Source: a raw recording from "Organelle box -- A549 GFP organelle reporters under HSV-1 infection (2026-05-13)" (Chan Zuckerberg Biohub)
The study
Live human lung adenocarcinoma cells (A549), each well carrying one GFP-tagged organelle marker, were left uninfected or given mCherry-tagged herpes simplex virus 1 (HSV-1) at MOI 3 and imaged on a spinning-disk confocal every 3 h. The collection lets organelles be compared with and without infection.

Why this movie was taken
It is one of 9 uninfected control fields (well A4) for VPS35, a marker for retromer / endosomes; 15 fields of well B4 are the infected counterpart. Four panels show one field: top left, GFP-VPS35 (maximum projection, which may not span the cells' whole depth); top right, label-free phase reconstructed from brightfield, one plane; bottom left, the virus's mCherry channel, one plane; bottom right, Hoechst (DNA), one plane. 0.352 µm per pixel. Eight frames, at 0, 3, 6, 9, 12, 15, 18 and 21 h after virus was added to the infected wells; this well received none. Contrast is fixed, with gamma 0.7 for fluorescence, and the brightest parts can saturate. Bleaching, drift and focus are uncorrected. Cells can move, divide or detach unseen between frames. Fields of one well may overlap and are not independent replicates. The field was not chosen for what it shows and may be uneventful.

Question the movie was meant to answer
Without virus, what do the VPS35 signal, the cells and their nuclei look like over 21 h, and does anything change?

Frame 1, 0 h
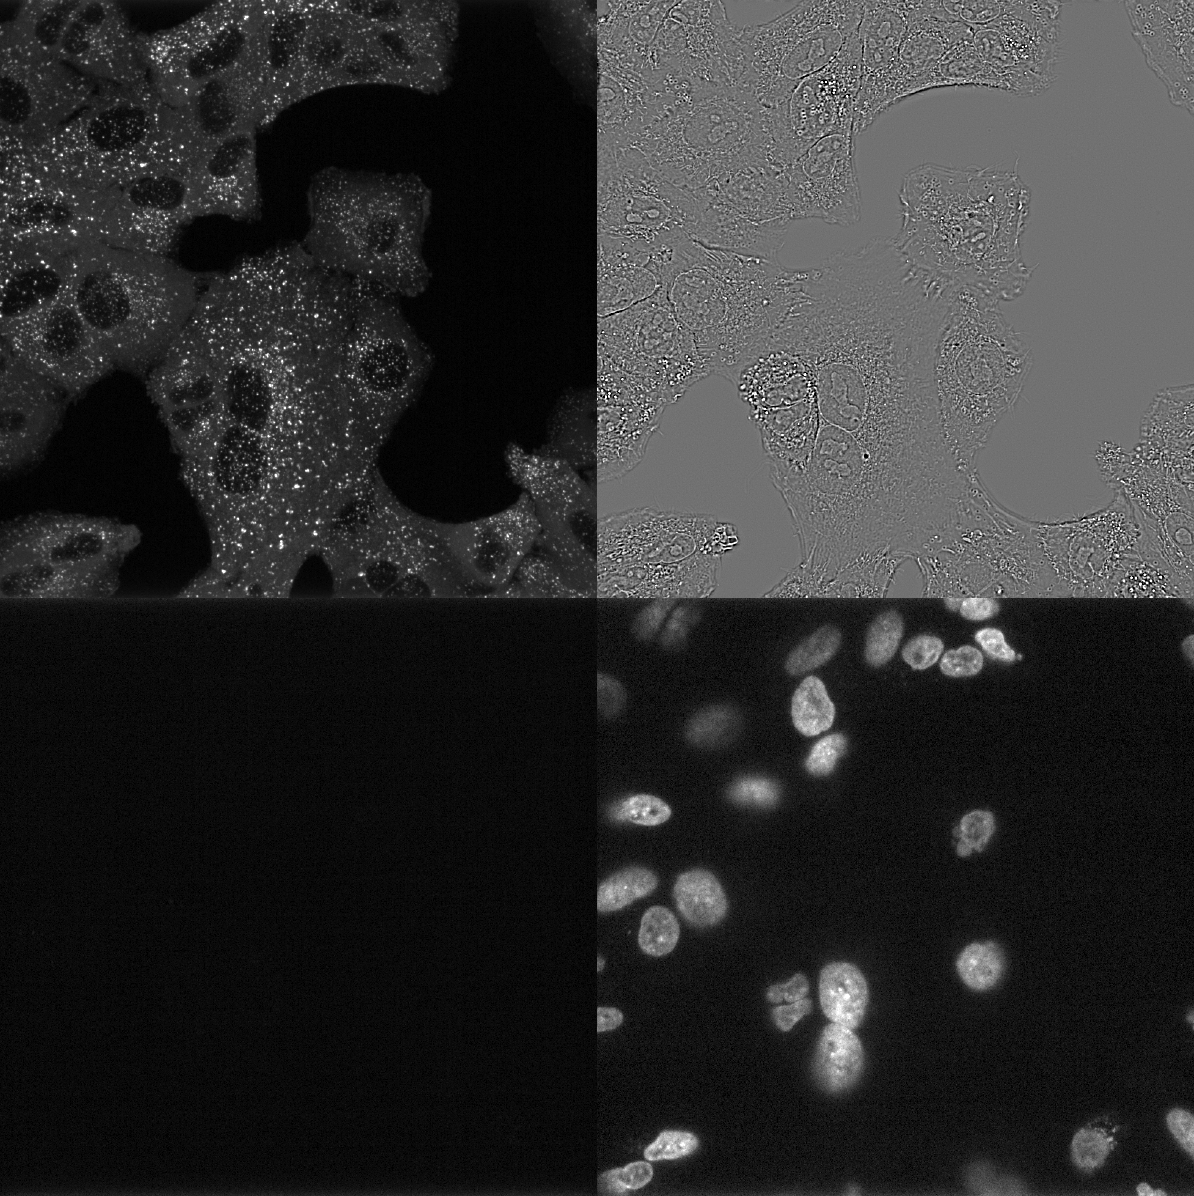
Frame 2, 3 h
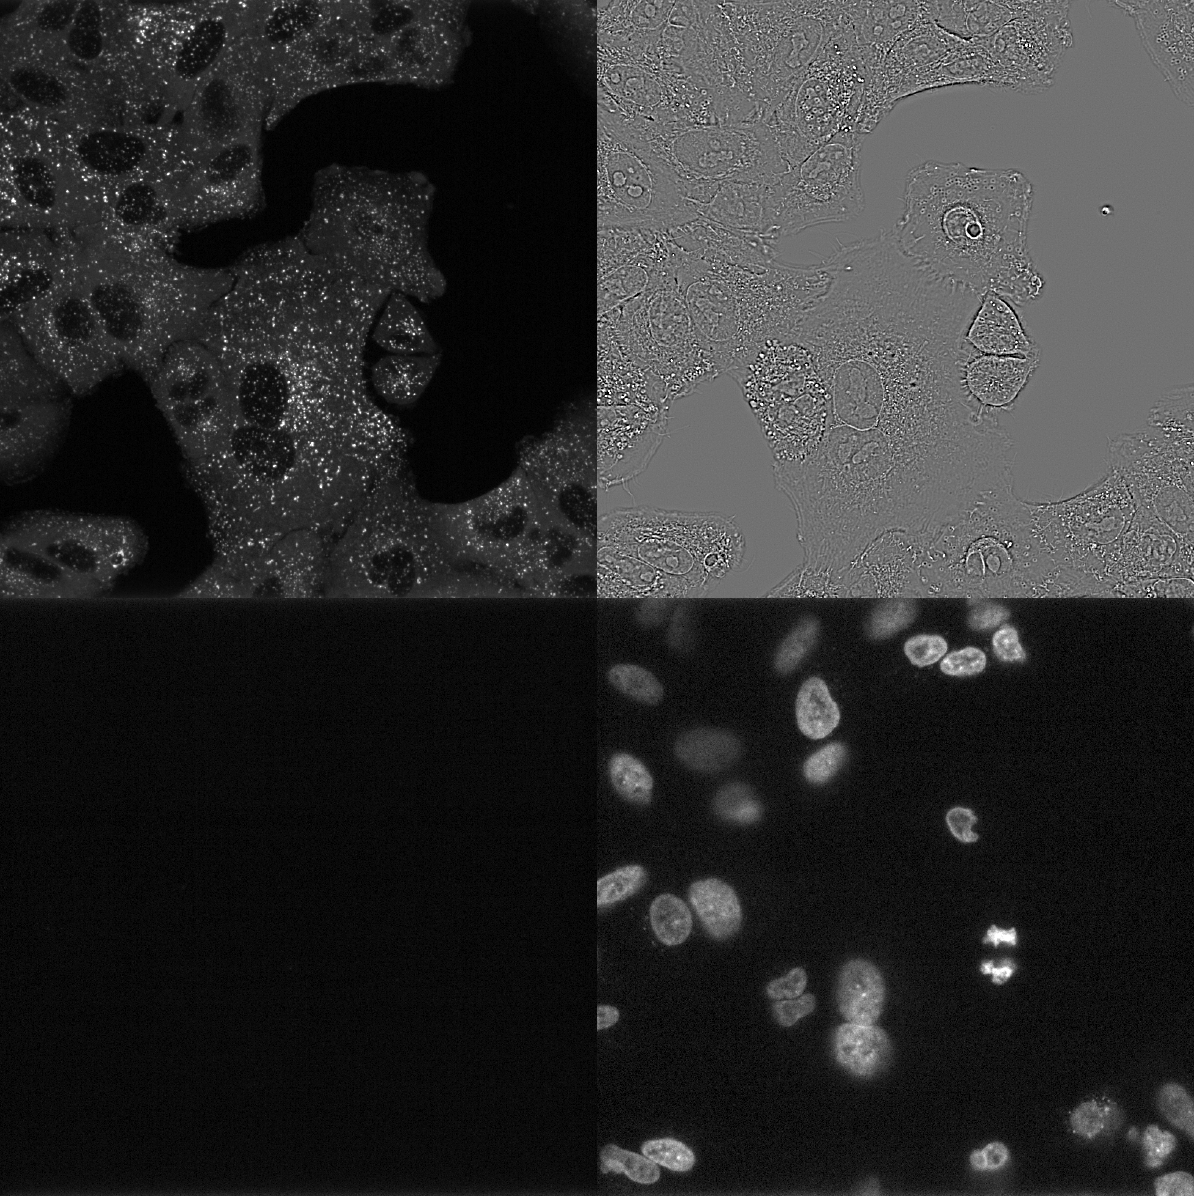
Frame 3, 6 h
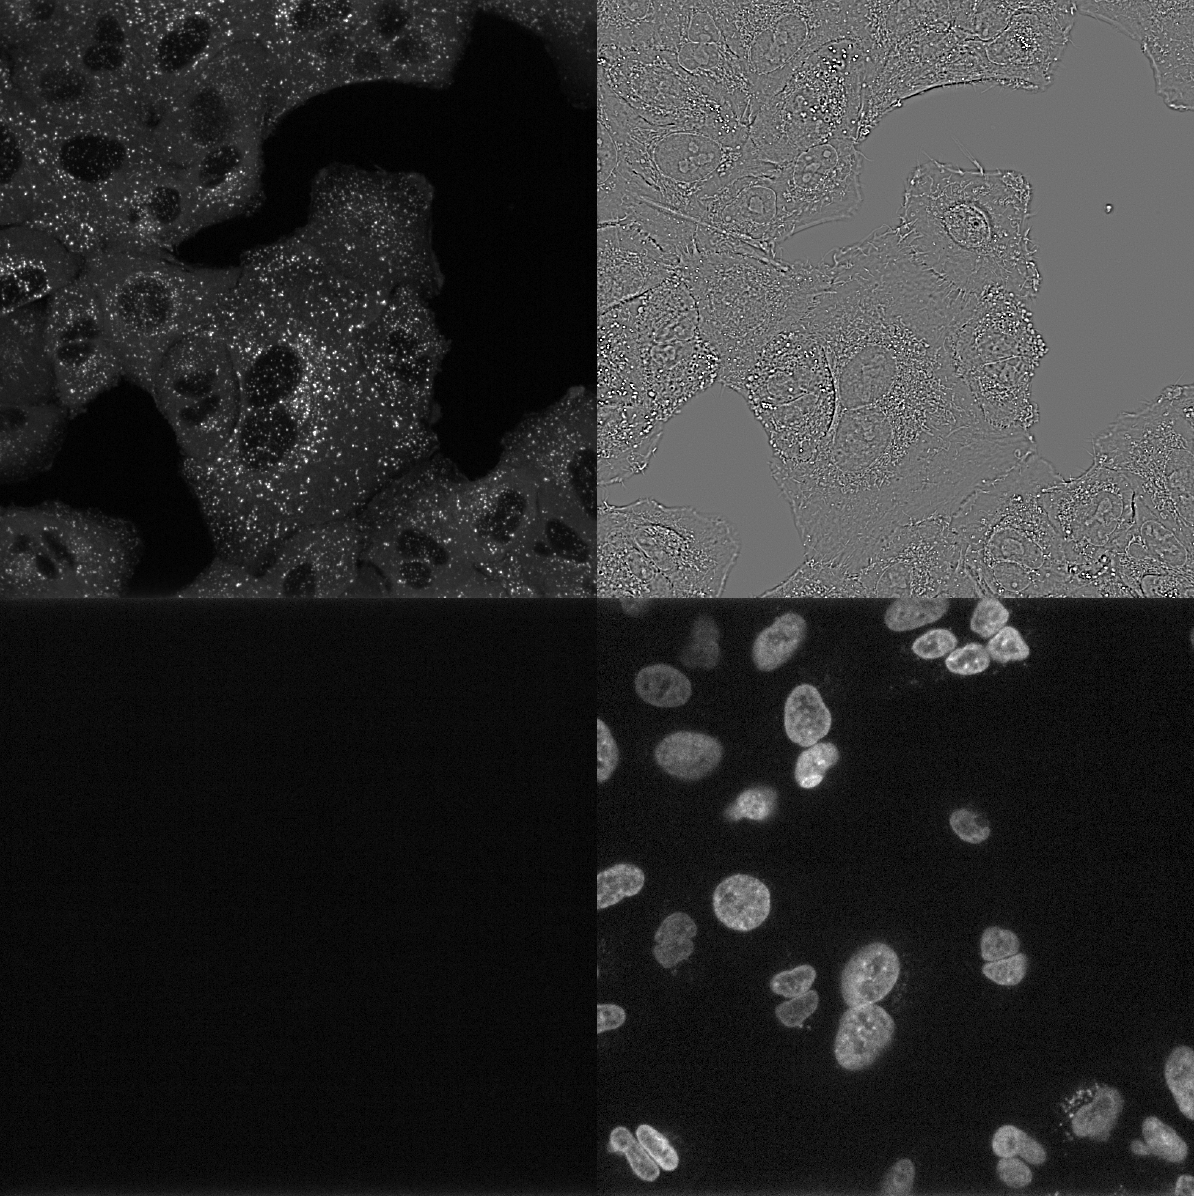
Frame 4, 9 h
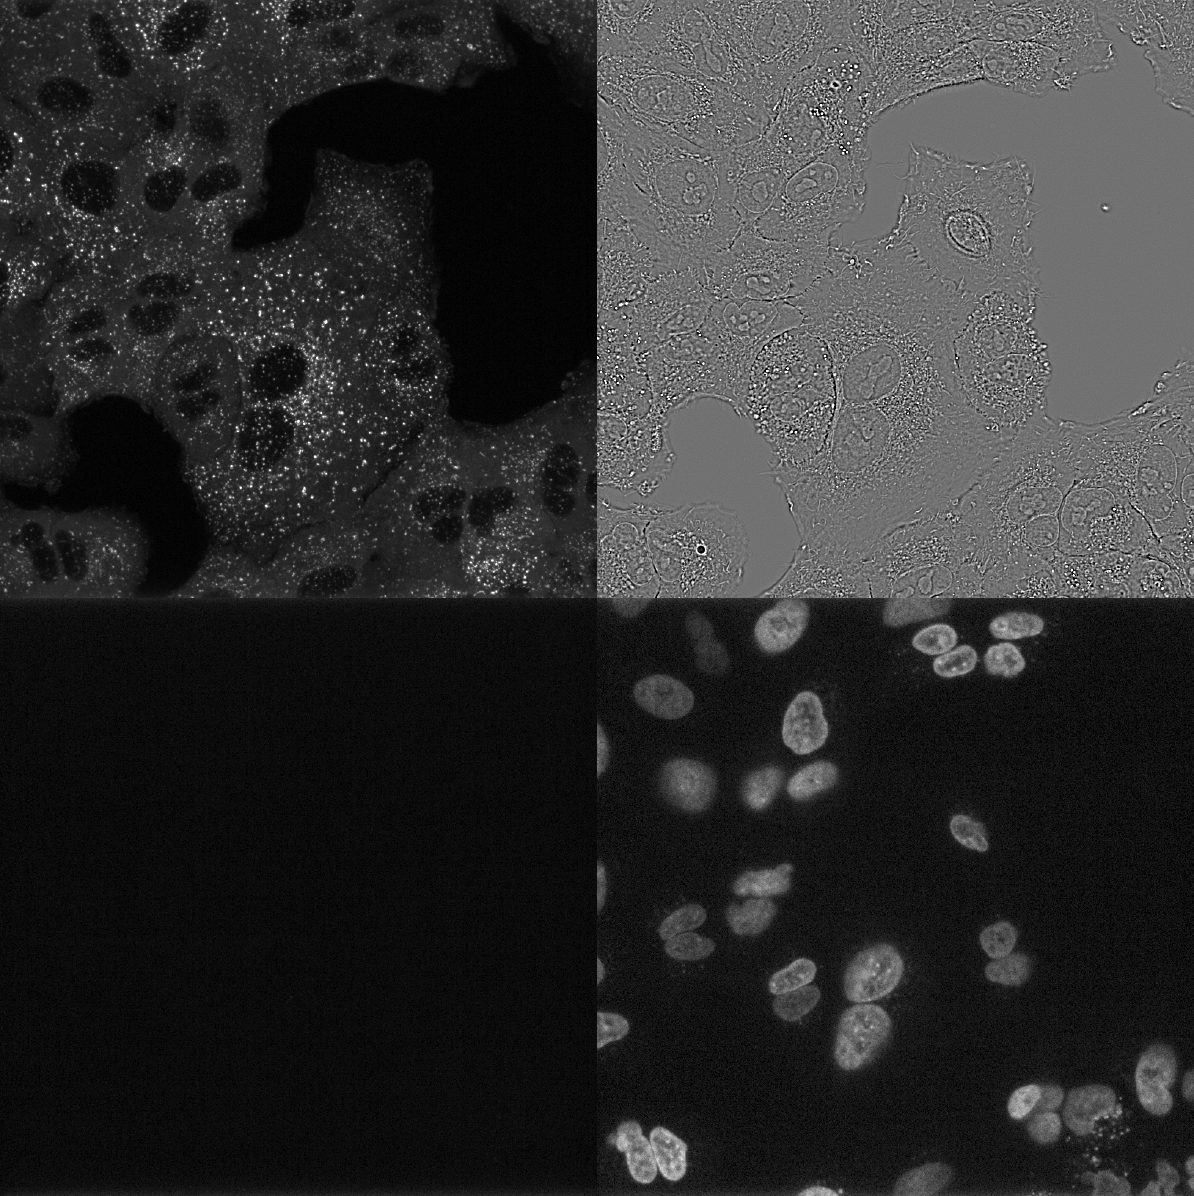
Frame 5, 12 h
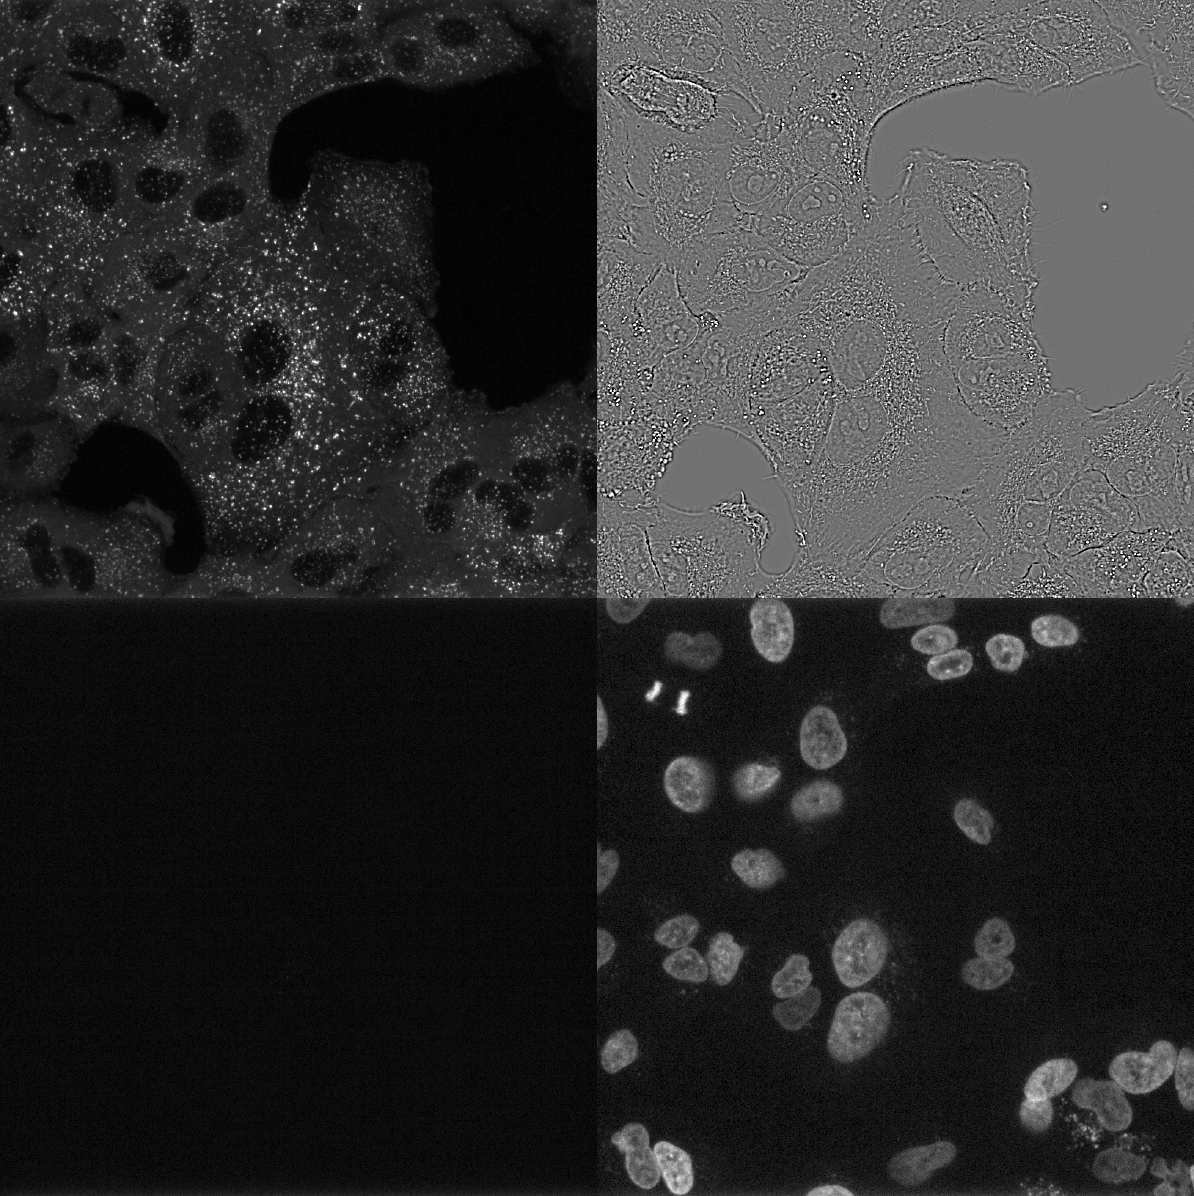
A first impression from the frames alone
Extranuclear Hoechst specks accumulate, forming a halo in the giant cell's endosome-rich cytoplasm. Seen: few specks at 0 h apart from one lower-sheet cell. From about 12 h, and clearly at 15-21 h, many small specks surround the giant nuclei in the region where VPS35 puncta are crowded, while most young cells show few. The earlier notes report a rise in two other control fields. Inference: specks may be dye trapped in lysosomes or late endosomes, cytosolic DNA or mitochondrial nucleoids. A non-dividing cell could accumulate more because it never dilutes its contents. In infected wells such specks could be misread as viral or cytosolic DNA.

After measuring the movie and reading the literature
Blue-channel specks build up around cell nuclei
Over 21 hours, specks in the DNA-dye channel increased around nuclei in all four uninfected fields examined, all from one well, and on average they also glow faintly red, more than dye-stained DNA of similar brightness does; what they are was not tested.

Live A549 cells stained with Hoechst should show blue nuclei and little else. Here the cytoplasm does not stay dark: small specks gather around nuclei, including the paired nuclei of a giant cell. In the field, specks rise from 33 to about 240 while cell-free ground stays at 2-6. The same net rise occurs in 4 of 4 control fields, but these share one well and may overlap, so this is one independent replicate.

Focus is the main danger, since Hoechst is one plane and early frames are blurred. Blurring the giant cell's late frames to its early sharpness hides most specks (28 to 0, 46 to 5, 61 to 10), so its apparent emptiness at 0-3 h proves nothing by itself. The rise survives where sharpness is matched: 3 and 11 specks at 6 and 9 h against 46 and 61 at 15 and 18 h in that cell, and an increase in 3 of 3 sharpness classes across the control nuclei. I regard the rise as real but its size from 0 h as probably exaggerated.

What the specks are was not tested directly. The red channel, empty of virus here, offers a clue. Averaged over specks, it shows 0.70-1.22 units of excess in 4 of 4 control fields; equally bright Hoechst foci inside nuclei show 0.03-0.10 and random cytoplasm about zero. As a group the specks are therefore not simply Hoechst on DNA. But only 12-18% of single specks stand out in red, where 5% would by chance, so a subset could carry the signal, and some DNA-containing specks are not excluded. Whole nuclei are also slightly red, which cuts the contrast to about tenfold.

Lysosome-like bodies, autofluorescent or dye-loaded, fit the perinuclear position and red signal best; this is inference. Overlap with VPS35 exceeds chance at only 2 of 5 times in the giant cell. The idea that non-dividing cells accumulate more is not supported: a pair born at 3 h gained specks while one undivided isolated cell gained few, though cells with the largest nuclei have moderately more.

Specks are present in 2 of 2 infected fields, but a rise there is unclear because nuclear rims and rounding disturb the counts.

The record mentions none of this and has no paper. The nearest work I opened, PMC4246133, shows Hoechst changing emission in acid or after UV, in fixed cells. What remains new is a timed count and an average red co-signal, a modest practical warning: in these wells Hoechst-channel specks should not be scored as viral or leaked DNA without time-matched, focus-matched and unstained controls.

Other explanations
Not all exclusive.
1. Pure autofluorescence without dye (part of the best explanation; about 20%): for, red co-signal; against, none measured; needs unstained cells.
2. Hoechst in acidic bodies, with or without autofluorescence (part of the best explanation; about 45%): for, rise with time and known pH-dependence; against, mCherry excitation should not excite ordinary Hoechst, and the dye schedule is unknown.
3. Cytosolic DNA or mitochondrial nucleoids (about 13%): for, punctate, cytoplasmic, and most specks are not individually red-positive; against, average red excess over Hoechst-matched nuclear foci. A DNA-positive minority is not excluded.
4. Focus as main cause (about 10%): for, a check shows blur hides specks, and early frames are blurrier; against, rise at matched sharpness in the giant cell from 6 to 18 h and in 3 of 3 sharpness classes. It probably exaggerates the rise from 0 h.
5. Taken-up cell debris (about 7%): fits the lower-right sheet; not tested.
6. Mycoplasma (about 3%): extranuclear Hoechst specks are its usual sign; against, perinuclear clustering, patchiness by cell, red signal. Not tested.
7. Noise or GFP bleed-through (about 2%): bare ground is flat; Hoechst contrast at 506-758 VPS35 puncta per frame is at most 0.4 units.

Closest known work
Nearest opened: PMC4246133 (opened in part). Same: Hoechst-family dye changes emission when protonated or UV-exposed. Differs: Hoechst 33258, fixed cells, green not red emission, no specks accumulating in live cells.
PMC7674423 (opened in part): Hoechst 33342 is protonatable and its fluorescence does not always track its amount; bacteria and membranes, not lysosomes.
PMC7352242 (opened in part): weak bases trapped in lysosomes; in the passages read Hoechst is only a nuclear stain.
PMC6952905 (opened in part): extranuclear Hoechst signal in mycoplasma or bacterial contamination; the rival.
PMC11468280 (opened in part): long live imaging with 14 nM Hoechst; passages found do not mention specks.
PMC6123973 (opened in part): live Hoechst for DNA content; no relevant passage found.
PMC6315453 (opened): no mention of Hoechst.
PMC5412314 (not opened; abstract): lipofuscin-like autofluorescence in retinal pigment cells.
Left as new: only the timed count in uninfected A549 cells and the average red co-signal. Searches covered open titles and abstracts; older or closed reports are likely.

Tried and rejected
Giant cell at 0-3 h as proof of absence: rejected, blur alone hides its specks. Could the data handling make it? The GFP projection can create chance VPS35 overlap (controlled by displacement), but Hoechst and red are single planes. The red result needs averaging; random sites and Hoechst-matched nuclear foci averaged identically give about 0 and 0.03-0.15. Gamma was inverted before measuring; 8-bit rounding and clipping at the black point remain. No frames were excerpted (8 of 8 used).
Strict VPS35 identity: overlap significant at 2 of 5 times. Phase granules: z from -1.5 to 3.2. Red specks counted on their own: at most 0.6 per 10^5 px, too faint, so whether red rises independently cannot be told; mean red per speck shows no steady trend. Nuclear-edge control in a check: uninterpretable. Cell tracking in a check used wrong coordinates and was repeated in a check.

